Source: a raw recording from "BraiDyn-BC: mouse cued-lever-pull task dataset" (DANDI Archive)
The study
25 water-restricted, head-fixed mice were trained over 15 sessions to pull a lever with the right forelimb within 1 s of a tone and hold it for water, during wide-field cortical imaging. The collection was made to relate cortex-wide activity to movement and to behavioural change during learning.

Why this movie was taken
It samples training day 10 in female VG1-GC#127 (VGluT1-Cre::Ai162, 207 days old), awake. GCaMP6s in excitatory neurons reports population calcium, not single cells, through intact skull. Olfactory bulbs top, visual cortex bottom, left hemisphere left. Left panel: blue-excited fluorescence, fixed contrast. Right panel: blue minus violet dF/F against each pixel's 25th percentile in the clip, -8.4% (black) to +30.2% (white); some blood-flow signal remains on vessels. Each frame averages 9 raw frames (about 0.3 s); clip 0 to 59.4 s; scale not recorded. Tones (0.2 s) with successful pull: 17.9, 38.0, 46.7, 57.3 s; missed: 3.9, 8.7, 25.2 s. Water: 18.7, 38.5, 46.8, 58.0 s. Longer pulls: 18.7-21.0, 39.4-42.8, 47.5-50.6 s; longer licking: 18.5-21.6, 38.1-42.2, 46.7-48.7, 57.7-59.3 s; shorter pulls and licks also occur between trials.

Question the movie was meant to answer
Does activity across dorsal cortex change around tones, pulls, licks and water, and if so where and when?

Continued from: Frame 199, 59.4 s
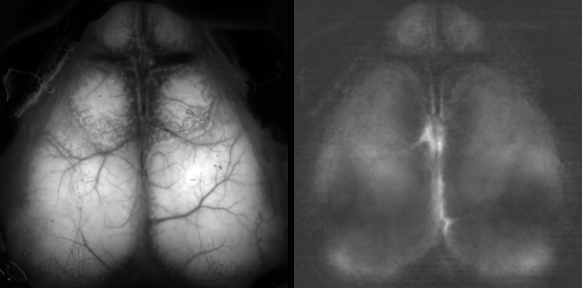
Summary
Excitatory neurons in dorsal cortex share thalamic, callosal and neuromodulatory input, so GCaMP6s reports coordinated regional states, not single cells. Activity shifted between states, often within 0.3 s. Large bilateral surges took two main forms. Front-and-side surges, covering frontal-motor and probable whisker, mouth or auditory-border cortex, came at 2.1, 12.6, 13.8, 24.9, 30.6, 37.2 and 37.8-38.1 s. Broader surges that included retrosplenial or visual cortex came at 4.2, 6.3, 18.3 and 33.9 s. Most began within about 0.3 s of a logged lick or pull; 12.6, 24.9 and 37.2 s did not. Between surges, visual cortex was sometimes high while lateral somatosensory cortex was low (3.9, 26.1, 33.0, 36.3 s), or lateral and posterior visual patches stood out (24.6, 45.3 s).

All four rewarded trials showed bilateral somatosensory activity during pulling or licking (19.2-21.3, 39.0-42.9, 47.7-49.2, 58.2-59.4 s), probably from touch and posture feedback. Surges fell by about half in 0.3 s, with or without blood-signal correction, suggesting brief drive that is withdrawn, helped by inhibition. The midline sinus brightened mainly during licking and pulling, so it reports blood volume or brain displacement more than firing.

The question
Partly. Activity changes most clearly around movement. At the 13 starts of separate lick or pull bouts the dorsal-cortex signal reached 9% on average, against about 5% at shifted times, often just before the logged contact. Central somatosensory cortex averaged 8% during logged movement and 2% outside it. Tones are less consistent: a surge with licking followed the tone at 3.9 s (missed) and at 17.9 s (successful), none followed at 25.2 s, when the mouse neither licked nor pulled, and activity was already rising before the tones at 8.7, 38.0 and 46.7 s. So neither sound nor success is the main driver. This fits work in which widespread cortical activity before licking mostly reflects preparatory movement [PMC8285666]. Surges also sat at movement starts in this mouse's resting recording, without tones, but in a day-12 session activity rose about 1 s after movement starts. Water, licks and pulls overlap and there are only four successes, so their effects cannot be separated.

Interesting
First, front-and-side surges also occur with no logged lick or pull (12.6, 24.9, 37.2 s), once while the body was nearly still. They may be whisking, facial or arousal states. Abnormal discharges in some GCaMP6 lines also favour front and lateral cortex on both sides [PMC5604087]. I am confident that the surges recur, but not of their cause. Face video, pupil tracking and cortical electrodes would separate these.

Second, visual cortex is often active while lateral somatosensory cortex is low, after a miss, before licking and between trials. This may be an internal quiet state unrelated to disengagement. My confidence is moderate, because blood absorption may deepen troughs. Long recordings in darkness, with GFP-control mice and locomotion tracking, would help.

Third, the olfactory bulbs vary separately from cortex: high when much of it is low (1.8, 11.4, 23 s), but also high during active somatosensory states (49.5 s). Mitral and tufted cells may follow sniffing or odour. The separation is clear, the cause is a guess; respiration recording and naris occlusion would test it.

